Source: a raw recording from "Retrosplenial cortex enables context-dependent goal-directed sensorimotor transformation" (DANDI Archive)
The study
Thirsty head-fixed mice learn to lick for water within 1 s of a 3 ms deflection of one whisker, but only during one of two background noises, which alternate every 20 trials. Licking after a 10 ms tone is always rewarded. The authors ask how context changes the flow of cortical activity from sensation to movement.

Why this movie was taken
It is one of many sessions, not chosen for its content. Widefield fluorescence of the left dorsal cortex through the skull, awake mouse; GCaMP6f in layer 2/3 excitatory neurons (line inferred). One dF/F panel: brighter means more population calcium, but blood volume also alters brightness (no haemodynamic correction). Grey runs from -2.0% to +3.1% after subtracting each pixel's 25th percentile. Single cells are not resolved. Anterior right, lateral up, midline at bottom; top right corner is outside the brain and can flicker. Approximate positions (x, y %): whisker S1 (36,42), auditory (26,18), whisker M1/M2 (70,81), retrosplenial (43,90). Pixels 27.8 µm; 15 raw frames averaged per frame, 0.15 s apart. Events: 2.9 s whisker deflection, brown noise (whisker unrewarded); 12.6 s tone, pink noise (whisker rewarded); 20.5 s no-stimulus trial; no lick response in any. Other movements are not listed.

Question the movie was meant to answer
Does cortical fluorescence change around the whisker, tone and no-stimulus trials, where and when, and does it change at other times?

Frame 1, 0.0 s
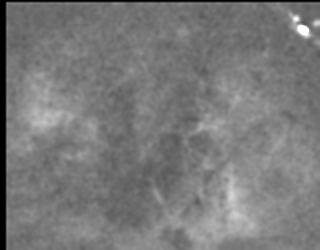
The system is the left dorsal cortex of an awake, thirsty mouse, seen through GCaMP6f in layer 2/3 excitatory neurons, whose calcium rises as they spike. Each point sums many cells and their processes. In the known whisker pathway, a deflection travels through brainstem and thalamus to whisker S1, which excites whisker motor cortex within tens of milliseconds; tones reach auditory cortex by a separate route. In trained mice, frontal and motor areas can turn such input into licking. The experiment asks whether background noise, which sets the whisker's reward value, changes that flow. The first deflection comes at 2.9 s in brown noise, where it earns nothing.

Before any listed stimulus, the cortex is already unevenly active. Calcium signal is modestly raised in posterior cortex, probably visual or neighbouring association areas, and in medial frontal cortex around whisker M1/M2, while whisker S1 and retrosplenial cortex sit near or below the mid-level and auditory cortex does not stand out. This pattern fits ongoing internal activity or unlisted movement, which one frame cannot separate. The thin branching lines probably follow surface vessels, so blood volume or slight brain motion contributes to the medial pattern too.

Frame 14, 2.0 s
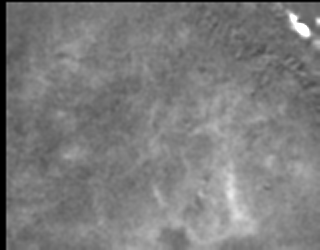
Small, separate groups of somatosensory neurons fire together long before the whisker deflection at 2.9 s. At 0.3 s calcium rises sharply in an elongated patch posterolateral to the whisker S1 landmark, close to whisker S2, and in a smaller spot medial to S1. This compact shape and speed fit a brief spiking burst better than blood volume. Self-generated whisker movement or touch could drive it, as could spontaneous activity; without movement records the cause stays open.

At 0.45 s, as both foci fade, signal steps up across central sensorimotor cortex (by about 1%), around the tongue and jaw areas and beside the midline, and subsides over the next 0.3 to 0.5 s. Fine ripples appear at the anterolateral edge in that same frame, so the mouse probably moved; the spread-out part of this rise may therefore be motion as well as spiking.

The posterior activity has faded by 1.4 s, so it was a passing state. The narrow medial frontal streak keeps its shape, which favours a vessel-related contribution there over neuronal activity alone. At 2.0 s the edge ripples return, so small changes there are unreliable.

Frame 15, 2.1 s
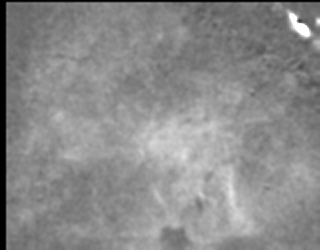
Neurons in central sensorimotor cortex probably become active together about 0.8 s before the whisker deflection, so the stimulus cannot be the cause. Signal climbs over two 0.15 s steps, starting at 2.0 s in the same frame as the anterolateral edge ripples, and reaches almost 1.9% in a broad patch anteromedial to the whisker S1 landmark, between it and whisker M1/M2. In mouse maps this territory probably includes forelimb and hindlimb somatosensory cortex and adjoining motor cortex. A paw or posture movement beginning at 2.0 s, with its sensory feedback, is the simplest cause; a spontaneous burst remains possible.

The rise is not confined there. The whisker S1 landmark gains nearly as much in the last step (0.8% against 1.0%), though it peaks at half the level, and a band of posterior cortex joins. The regional shape and the lack of paired light-dark edges inside the patch fit spiking, but a small movement can also brighten cortex broadly within one step, so part of the widespread component may not be calcium. The medial frontal streak rises little, again favouring a vessel contribution there.

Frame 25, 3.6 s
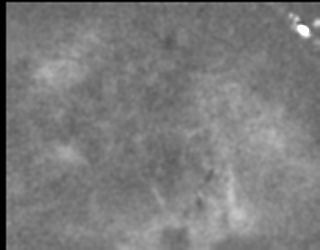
The cortex responds to the unrewarded whisker deflection, first in whisker S1 and then on the auditory side. The earlier central sensorimotor burst fades from about 2.5 s, leaving whisker S1 quiet and activity remaining mainly around the tongue and jaw areas at 2.9 s. In the first frame after the deflection, at 3.0 s, calcium rises by about 0.6% in and just medial to the whisker S1 landmark, its sharpest local rise of the recording so far, fitting thalamic input. One step later, at 3.1 s, a stronger rise of about 1% appears in an elongated patch astride the auditory landmark, crossed by a dark vessel. That patch could reflect sound from the stimulator, secondary somatosensory cortex nearby, or both; a single trial cannot separate these.

Whisker M1/M2 gains a small, brief rise at 3.1 s, weak enough to be ordinary fluctuation. Tongue and jaw cortex falls over 3.0 to 3.5 s. Trained mice in a delayed-licking task suppress orofacial cortex after a whisker stimulus (PMC8285666), but here the area was already raised, so its activity may simply have been ending.

A small posteromedial focus, probably visual or association cortex, peaks around 3.3 s. By 3.6 s S1 is near its earlier level and the auditory signal is weaker, with at most a faint frontal rise. No lick follows, so nothing here implies a lick command.

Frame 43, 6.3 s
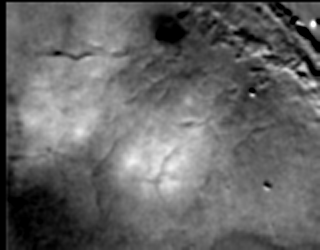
The mouse probably begins a vigorous body movement at about 6.15 s, more than 3 s after the deflection, and sensorimotor cortex is strongly active with it by 6.3 s. The clearest calcium rise fills cortex medial and anterior to whisker S1, probably limb and trunk somatosensory cortex with adjoining motor cortex, and leads by one step a second rise in posterior cortex, probably visual or association areas, where movement can raise activity in other mice. Vessels and the lateral edge gain paired light-dark borders, showing that the brain shifted, so the darkening posteromedially and laterally may be motion rather than falling activity.

Smaller events come first. The auditory region, weaker at 3.6 s, flares again at 3.75 to 3.9 s, almost as high as after the deflection. At 4.35 s anterolateral motor and tongue/jaw motor cortex become active; by 4.5 s central sensorimotor cortex joins, and by 4.65 to 4.8 s it dominates while the frontal activity has gone. Activity thus passes from orofacial motor toward limb cortex within about 0.4 s, perhaps with successive small movements, perhaps as a spontaneous burst. The auditory region brightens again from 5.8 to 6.0 s without a listed stimulus, so its earlier rise may not have been purely stimulator sound.

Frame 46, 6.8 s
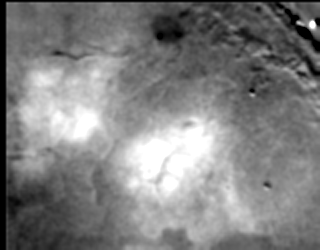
Limb and trunk sensorimotor cortex becomes still more active, as if the probable body movement continues or restarts. Calcium rises in several foci at 6.5 s, including a new anterolateral one that may be forelimb cortex, eases slightly at 6.6 s, then surges across the whole territory by 6.8 s, where it exceeds the top of the display range. This uneven course suggests renewed volleys of spiking, perhaps from successive limb movements and their feedback, rather than one decaying calcium transient.

Posterior cortex, probably visual or association areas, follows the same course: up at 6.5 s, slightly down at 6.6 s, up again at 6.8 s, most at its anteromedial edge. The shared dip suggests a common drive, such as arousal or movement, though brain motion could also imprint on both. Around whisker M1/M2 a narrow strip brightens by about 1% at 6.6 s and persists, so neurons may now be adding to any vessel signal there. Whisker S1 stays comparatively quiet and the auditory region dims slightly, so the activity is widespread but selective.

Vessel borders soften and the posteromedial darkening lifts, supporting a motion contribution to that darkening. The central rise grows as these signs weaken, which favours real neuronal activity.

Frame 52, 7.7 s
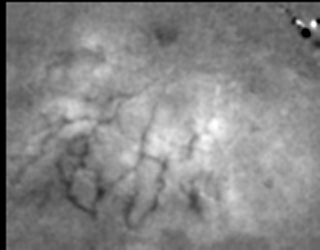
The burst in limb and trunk sensorimotor cortex ends while activity moves forward into orofacial and frontal cortex, and surface arteries probably begin to dilate. Central calcium stays at the top of the display range to about 7.05 s, then falls to 7.35 s and more slowly after; posterior cortex peaks at 7.2 s and breaks into smaller foci as it fades. Such a fall fits spiking subsiding and GCaMP6f calcium clearing. Meanwhile tongue and jaw sensory and motor cortex and anterolateral motor cortex keep rising to about 7.5 s, with a focus between the two tongue and jaw areas. Licking-like or other face movement could recruit them, but none is listed.

Around whisker M1/M2 the strip peaks at 7.4 s and is much weaker by 7.7 s, so neurons probably contribute there. A focus at whisker S2 also sharpens at 7.4 s. Edge ripples at 7.4 to 7.5 s and a brain shift of roughly 10 µm by 7.7 s mark renewed movement; the broad dimming in that last step is probably partly motion.

From 7.2 s a branching network darkens steadily, about a second after the activity began, without the paired borders of brain shift. Widening arteries carry more light-absorbing blood, as in known neurovascular coupling, so part of the late dimming may be vascular.

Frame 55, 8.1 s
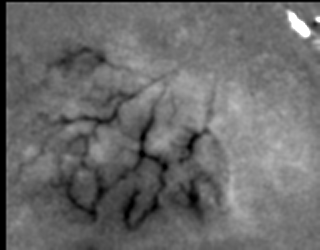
Surface arteries very probably dilate more strongly now, as the delayed blood-flow response to the activity of 6.3 to 7.0 s. The branching network darkens at each step, most steeply from 8.0 to 8.1 s, and more branches become visible while keeping their positions. This fits wall muscle relaxing and more light-absorbing blood filling the vessels, better than brain shift, despite slight edge ripples at 7.8 to 8.0 s. Branches over the auditory region darken too, although it was less active, so the dilation reaches beyond the strongest burst; arousal or conducted dilation could contribute.

One last neuronal event lingers: paired foci between the tongue and jaw sensory and motor areas hold near 1.5% through 7.8 to 8.0 s, then lose about a third by 8.1 s, which suggests ebbing orofacial spiking. That last step dims almost the whole cortex, most in central sensorimotor cortex (over 1%) and in the medial tissue between vessels, where falling calcium and rising capillary blood cannot be separated. Frontal cortex stays modestly raised, away from the darkest vessels.

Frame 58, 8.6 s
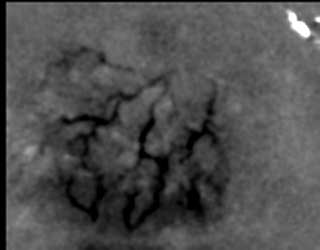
Blood-volume changes come to dominate the signal, and the arterial dilation very probably keeps growing. The central and anterior branches darken and look thicker through 8.6 s. One anterior branch darkens progressively from its junction toward its lateral part, which could reflect dilation spreading upstream along the vessel wall; in other awake mice, pial dilation travels upstream at about 1 mm/s (PMC7481125). The largest step, from 8.4 to 8.6 s, comes without measurable shift of the vessels, so the widening is not explained by sideways brain motion.

Medial tissue between the branches also darkens, probably from capillary blood filling plus falling calcium. Frontal cortex, including the strip near whisker M1/M2, loses its modest elevation after 8.2 s. Those large vessels are not visible there, so ebbing neuronal activity is a good explanation, though diffuse blood volume could add, as much of the cortex dims together in the last step. A small focus at whisker S2 brightens around 8.2 to 8.4 s, then weakens, perhaps a brief local burst. No listed stimulus occurs, so none of this is sensory-evoked by the task.

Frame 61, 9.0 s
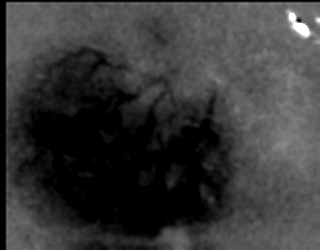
Blood probably fills the posterior and medial cortex diffusely, as the arterial dilation passes into the tissue between the branches. Tissue near the midline darkens at 8.7 s, darkening reaches posterior and lateral cortex by 8.9 s, and by 9.0 s medial, posterior and whisker S1 tissue lies at or near the display floor, so its true depth is hidden; auditory and tongue/jaw cortex fall only about half as far. The dark area has a fairly sharp anterior border just short of whisker M1/M2, as if limited to one vascular territory.

The last step, almost 0.8% in posterior cortex, is fast for arterial dilation alone. Loss of remaining calcium, venous filling or a change in brain height could add, and one frame cannot separate these. Sideways brain movement or a vigorous body movement is less likely, because the edge ripples that marked movement at 6.3 and 7.5 s are absent. The dark area therefore does not show that neurons fell silent.

Frontal cortex anterior to whisker M1/M2 holds near its earlier level and only looks bright beside the dark zone. The swelling branches may include veins.

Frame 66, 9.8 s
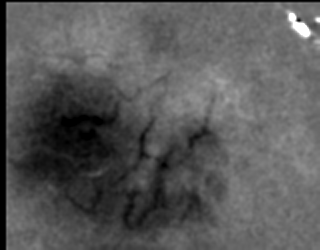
The darkening lifts unevenly, about two thirds of it within 0.8 s, so its deepest part was transient and very probably vascular rather than silenced neurons. Posterior and lateral tissue lightens first, at 9.2 s, whereas medial sensorimotor cortex stays near the display floor until 9.3 s and then recovers steeply to 9.8 s. Branches that were broad at 9.4 s look much narrower by 9.6 s. Blood draining from small vessels and veins would explain this, since arterial relaxation usually takes longer; a pale patch at the midline fades alongside, perhaps as a large midline vessel regains blood.

Posterior cortex medial to the auditory region, probably visual or association areas, darkens again slightly from 9.3 to 9.5 s and recovers least, keeping a smooth dark zone with the posteromedial tissue, perhaps from lingering capillary or venous blood.

From 9.4 s, cortex around the tongue and jaw sensory area and tissue around the auditory region become modestly bright. Renewed spiking is possible, but blood clearance could produce the same rise, and no listed stimulus occurs.

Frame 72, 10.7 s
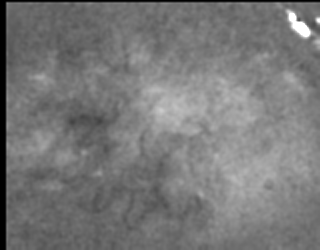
Blood volume very probably returns toward its earlier level, while orofacial and frontal neurons probably become active without a listed stimulus. Posterior cortex stays dark to about 10.1 s, then lightens steadily, with only a faint band left by 10.7 s. Medial sensorimotor tissue darkens again between 9.8 and 9.9 s and stays dark to about 10.5 s, then clears quickly as its branches fade. Recovery was therefore interrupted there, perhaps by a second, weaker blood filling.

Tongue and jaw sensory cortex, raised since 9.6 s, brightens further from 10.4 s, and anterolateral motor cortex rises alongside it; by 10.7 s the activity spans these areas, the cortex between them and whisker S1, and a broader frontal area. Frontal tissue had barely darkened beforehand, so spiking, perhaps with face or limb movement, explains its rise better than blood clearance; nearer the draining vessels, both may contribute. Whisker S1 and the auditory region do not stand out.

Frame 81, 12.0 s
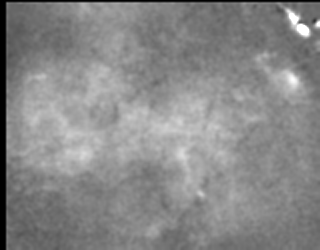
Activity passes from anterior to posterior cortex, then much of the cortex brightens together from 11.85 s, about 0.7 s before the tone, so the tone cannot be the cause. The anterior sensorimotor and frontal rise weakens by 11.1 s, as posterior cortex, probably visual or association areas, brightens sharply to about 1.9%; this weakens by 11.7 s without disappearing. Such a regional burst fits spiking, possibly linked to arousal or movement.

Medial sensorimotor tissue darkens again from 11.1 to about 11.7 s, and branches near whisker S1 stand out by 11.6 s. This probably reflects renewed blood filling, perhaps a delayed response to the activity around 10.5 s, so the clearing at 10.7 s was only temporary.

At 11.85 s signal steps up almost everywhere, in the same frame as ripples at the anterolateral edge, so the mouse probably moved. By 12.0 s the ripples are gone, yet posterior cortex, the whisker S1 region and tongue and jaw cortex stay raised, with a compact far-anterolateral focus, which fits movement-related spiking. Motion and fading blood absorption may add to the first, uniform step.

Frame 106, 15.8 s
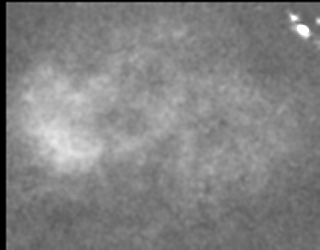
The pre-tone burst is still growing when it peaks at 12.3 s, and a new, sharp rise in orofacial cortex follows the tone. Posterior and tongue/jaw sensory cortex both exceed 2% at 12.3 s and fall by 12.6 s as the tone begins, leaving an arc from tongue/jaw cortex toward anterolateral motor cortex raised. The auditory region brightens modestly from 12.75 s to about 1.2% at 13.2 s, while its neighbours are flat or falling at first; this fits a small tone response, though comparable rises occurred without a tone. At 12.9 to 13.1 s tongue/jaw sensory cortex jumps from 1.0 to 2.6%, within half a second of the tone. Its timing suits a tone-triggered jaw or tongue movement or lick preparation, but no lick response follows, and the same area was bursting just before the tone, so coincidence remains possible.

The same cortex is active again as a compact focus at 13.7 to 14.0 s, with a smaller focus far anterior; both fade by 14.6 s. Posterior cortex rises at 13.4 s, and a compact focus at its anterior edge stands out near 14.0 s.

Posterior cortex, probably visual or association areas, then bursts from 15.2 s, peaking near 15.5 s, and its centre moves medially by 15.8 s, without a new listed stimulus. Medial tissue stays dim through 15.2 s, probably partly from lingering blood, then evens out.

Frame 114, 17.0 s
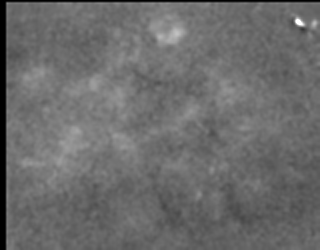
The posterior burst reaches its widest extent at 15.9 s, although its posterior core is already past its peak, then falls quickly quiet, without a listed stimulus. At 15.9 s calcium also rises in a posterolateral focus and along a band medial and anterior to whisker S1, while the S1 landmark stays less active, so activity spreads from the core to several areas, perhaps with movement or arousal. By 16.2 s most of this is gone, a fall that fits spiking stopping and GCaMP6f calcium clearing.

Smaller events follow. A small focus at or just lateral to the whisker S1 landmark stands out at 16.5 s and weakens by 16.8 s, possibly from self-generated whisking, and posterior cortex weakly reactivates at 16.7 to 16.8 s. Medial sensorimotor tissue darkens from 16.4 to 16.8 s, probably as blood volume rises after the burst.

A compact far-lateral patch, perhaps orofacial cortex, steps up at 15.9 s and then stays bright through 17.0 s while everything around it falls. Sustained local spiking is possible, but a sudden onset, fixed texture and a place near the edge leave an optical or vessel contribution open.

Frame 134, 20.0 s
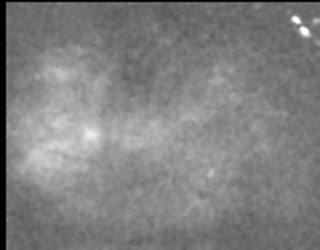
Activity again passes from sensorimotor to posterior cortex, ending in a strong posterior burst about 0.5 s before the no-stimulus trial, so nothing at that trial can explain it. By 17.4 s calcium rises broadly across whisker S1 and anterior sensorimotor cortex. By 18.0 s this is an arc plus a far-posterior focus, with frontal cortex weakly raised, and by 18.5 s activity is mainly posterior. Whisking or a posture change could drive this, as could spontaneous activity.

Anterior cortex darkens and medial branches stand out at 18.5 to 18.9 s, probably as blood volume rises after that burst; they fade by 19.5 s, when tissue beside the auditory region and medial to S1 brightens modestly. By 20.0 s posterior cortex, probably visual and association areas, is strongly active. A compact focus at its anterior edge recurs close to where one stood at 18.5 s, suggesting a repeatedly recruited local population.

The far-lateral patch, texture unchanged to 19.5 s, vanishes by 20.0 s as bright spots outside the brain change, favouring an optical origin over orofacial spiking.

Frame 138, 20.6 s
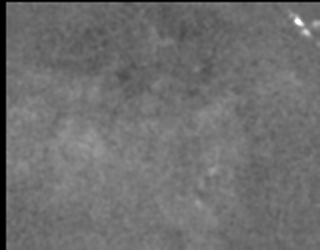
The posterior burst ends before the no-stimulus trial begins at 20.5 s, so this fall in activity belongs to the cortex's ongoing dynamics, not to the trial. The compact focus at the burst's anterior edge loses about half of its excess over the surrounding cortex by 20.1 s, while that surrounding posterior cortex, probably visual and association areas, stays active. The wider territory weakens at 20.3 s and is close to the mid-level by 20.4 s. The quick fall fits spiking stopping and GCaMP6f calcium clearing, and the focus's earlier decline suggests its neurons slowed first.

Weak activity in central and anterolateral sensorimotor cortex also fades by 20.4 s, so the decline extends beyond posterior areas. At 20.6 s a faint posterior patch remains, but the trial has barely begun, so this may be ordinary fluctuation. Lateral cortex, including tissue around the auditory region, is slightly darker; rising blood volume after the burst could contribute.

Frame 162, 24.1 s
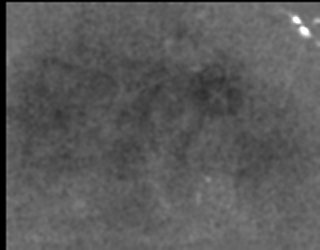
Cortical groups keep activating in turn during the no-stimulus trial, so these events must be internally generated or linked to unlisted movement. By 21.0 to 21.1 s calcium rises in an elongated patch beside whisker S2, close to where one stood at 0.3 s, together with posterior cortex and a focus near whisker M1/M2. Whisking could recruit several of these areas, but no lick response follows. The patch lies medial to the auditory-side signal seen after the whisker deflection, so it shows that secondary somatosensory cortex can activate without a stimulus rather than repeating that response.

Tongue and jaw sensory cortex darkens meanwhile, from 20.85 to 21.3 s. By 21.8 s a curved band just anterior to whisker S1, probably other body-surface somatosensory cortex, is active. A weaker band crosses S1 at 22.4 s, and an arc of lateral and tongue/jaw cortex dims at 22.5 s. Separate posterior and anterior foci appear at 22.9 to 23.1 s, a small focus between whisker S2 and the auditory region at 23.3 s, and anterior sensorimotor cortex dominates at 23.6 s.

By 24.1 s much of lateral, posterior and anterior cortex dims below its earlier level, most around tongue/jaw cortex again. Ebbing spiking plus rising blood volume is likely; brain motion could contribute, although edge ripples are absent.

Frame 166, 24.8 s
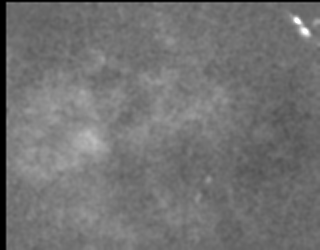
Posterior cortex enters another burst about 4 s after the no-stimulus trial began, so no listed event drives it. After the lingering dimness at 24.3 s, an elongated patch medial to the auditory region, probably lateral visual or association cortex, brightens at 24.4 s. It weakens and spreads by 24.6 s, then broader posterior cortex rises by 24.8 s with a compact focus at its anterior edge. This resembles the foci at 18.5 and 20.0 s, supporting repeated recruitment of a local population, perhaps through spontaneous activity, arousal or movement.

Frontal tissue near whisker M1/M2 brightens briefly at 24.3 s and largely fades by 24.6 s, when a band anteromedial to whisker S1 becomes active; the S1 landmark itself stays comparatively dim. Whisking or a limb movement could link these areas.

Most of the 24.1 s dimming reverses within 0.5 s, which makes rising blood volume a weaker explanation than I suggested and favours a neuronal lull or slight brain motion.

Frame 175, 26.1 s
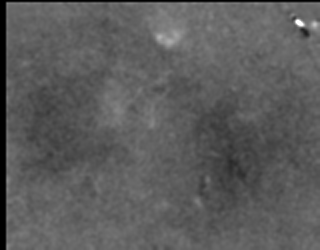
Posterior cortex ends its burst and swings below its earlier level, so its neurons probably fall briefly quiet together. The compact anterior-edge focus merges into broader activity by 24.9 s, which fades by 25.2 s and becomes a dark zone by 25.5 s. Partial recovery at 25.6 s, then renewed dimming through 26.1 s, looks too quick for blood volume alone; alternating spiking and pauses fit better, although blood may deepen the later dimming.

A small focus anterior to whisker S1 stands out at 25.5 s, then the tissue there dims. From 25.8 s, modest signal appears at the whisker S1 landmark and persists at 26.1 s, perhaps with self-generated whisking. Cortex around whisker M1/M2 darkens instead, possibly a local lull, but light-dark vessel edges suggest motion contributes.

The far-lateral patch brightens sharply as spots outside the brain change again, strengthening an optical or motion explanation over orofacial spiking. No listed stimulus occurs.

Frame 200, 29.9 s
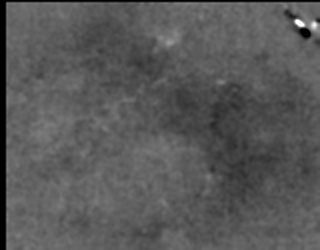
Cortical groups keep switching on in turn, now including retrosplenial cortex, about 6 s or more after the last listed trial began, so internal dynamics or unlisted movement must drive them. At 26.4 s a compact medial focus, probably limb or trunk cortex, stands out beside the still dark posterior cortex, and by 26.7 s central sensorimotor cortex, anteromedial to whisker S1, becomes modestly active. At 27.3 s much of posterior, lateral and anterior cortex is dim, except for small foci just lateral and anterior to the S1 landmark and a posteromedial strip; around tongue/jaw cortex the dimming lasts to 27.6 s. It largely reverses within the next 0.3 s, favouring a neuronal lull over blood volume alone, though motion could contribute.

At 27.9 s calcium rises together near whisker S2, in a band medial to S1 and close to the retrosplenial landmark, perhaps as movement or arousal engages several areas. A small focus appears in anterolateral motor cortex at 28.4 s. Posterior cortex, probably visual, jumps by more than 1% in one step at 28.7 s and fades through 29.9 s, fitting spiking that subsides.

Anterior sensorimotor cortex remains dim at 29.9 s, with faint dark branches suggesting that blood volume contributes there.

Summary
Layer 2/3 excitatory neurons across the dorsal cortex fire in shifting regional groups, and their GCaMP6f signal mixes with blood absorption and brain motion. Here the cortex was rarely quiet. Central sensorimotor cortex became active at 2.1 s, before the whisker deflection. At 3.0 s calcium rose in whisker S1, and at 3.1 s more strongly on the auditory side. From 6.3 to 7.0 s limb and trunk sensorimotor and posterior cortex were strongly active, probably during a vigorous movement, since vessel borders shifted too; activity then moved into tongue/jaw and frontal cortex to 7.5 s. Branching vessels darkened from 7.2 s, very probably through dilation, and by 9.0 s posterior and medial cortex had darkened diffusely, probably through blood filling rather than neuronal silence. About two thirds of this reversed by 9.8 s, with weaker darkening to about 11.7 s. A broad burst peaked at 12.3 s, before the tone, and tongue/jaw cortex rose sharply after it, at 12.9 to 13.1 s. Posterior bursts followed near 15.5, 20.0 and 24.8 s. The 20.0 s burst was ending as the no-stimulus trial began.

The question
The movie answers partly. Fluorescence clearly changes at other times: the largest rise (6.3 to 7.0 s) and fall (to 9.0 s) match no listed event. After the unrewarded whisker deflection, whisker S1 shows its sharpest local rise of the clip in the first frame (about 0.6% at 3.0 s), followed one step later by the auditory side (about 1%); a frontal rise is at best faint. Order and timing fit a response in S1. The auditory-side part is less certain, because similar signals recur near 3.9, 5.8 and 19.5 s without a stimulus. After the tone, the auditory region brightens modestly from 12.75 s and tongue/jaw sensory cortex climbs from 1.0 to 2.6% by 13.1 s, its steepest local rise in the clip. This fits a tone response or a small face movement, but the same area had burst at 12.3 s. Changes at 20.9 to 24.1 s, after the no-stimulus trial began, cannot be sensory-evoked by the task. In a GFP mouse from the same study, broad brightness steps of nearly 1% occur without any calcium indicator, so the broad rises here at 0.45, 2.1 and 11.85 s, which coincide with edge ripples, may be partly motion. One trial of each type, none with a lick response, cannot test context or the route to licking.

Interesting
1. A compact focus at the anterior edge of posterior cortex recurs at 18.5, 20.0 and 24.8 s within about 0.1 mm, and a similar one stands there near 14.0 s. It could be a local association or visual population that is repeatedly recruited. I am fairly sure it recurs, but unsure of its cause. Map it against visual areas, compare it with video of face and body, and image its cells with two-photon microscopy.

2. Vessel darkening begins about a second after the 6.3 s activity and spreads beyond the most active cortex. Another session of this mouse shows a similar branching pattern darkening after strong activity with brain motion, and a GFP mouse shows darkening branches without calcium. Neurovascular coupling plus arousal could explain it; I am confident of a vascular part. Record pupil size and isosbestic or reflectance signals alongside calcium.

3. The diffuse darkening at 9.0 s follows the branch darkening and partly reverses within about 0.8 s. Its last step is fast for arterial dilation alone, yet the edge ripples that marked earlier movement are absent. Capillary and venous filling is the likeliest cause, with a change in brain height or loss of calcium possible. I am confident it is not simple neuronal silence, but not of the mechanism. Combine haemodynamic imaging, motion tracking and body-movement recording.

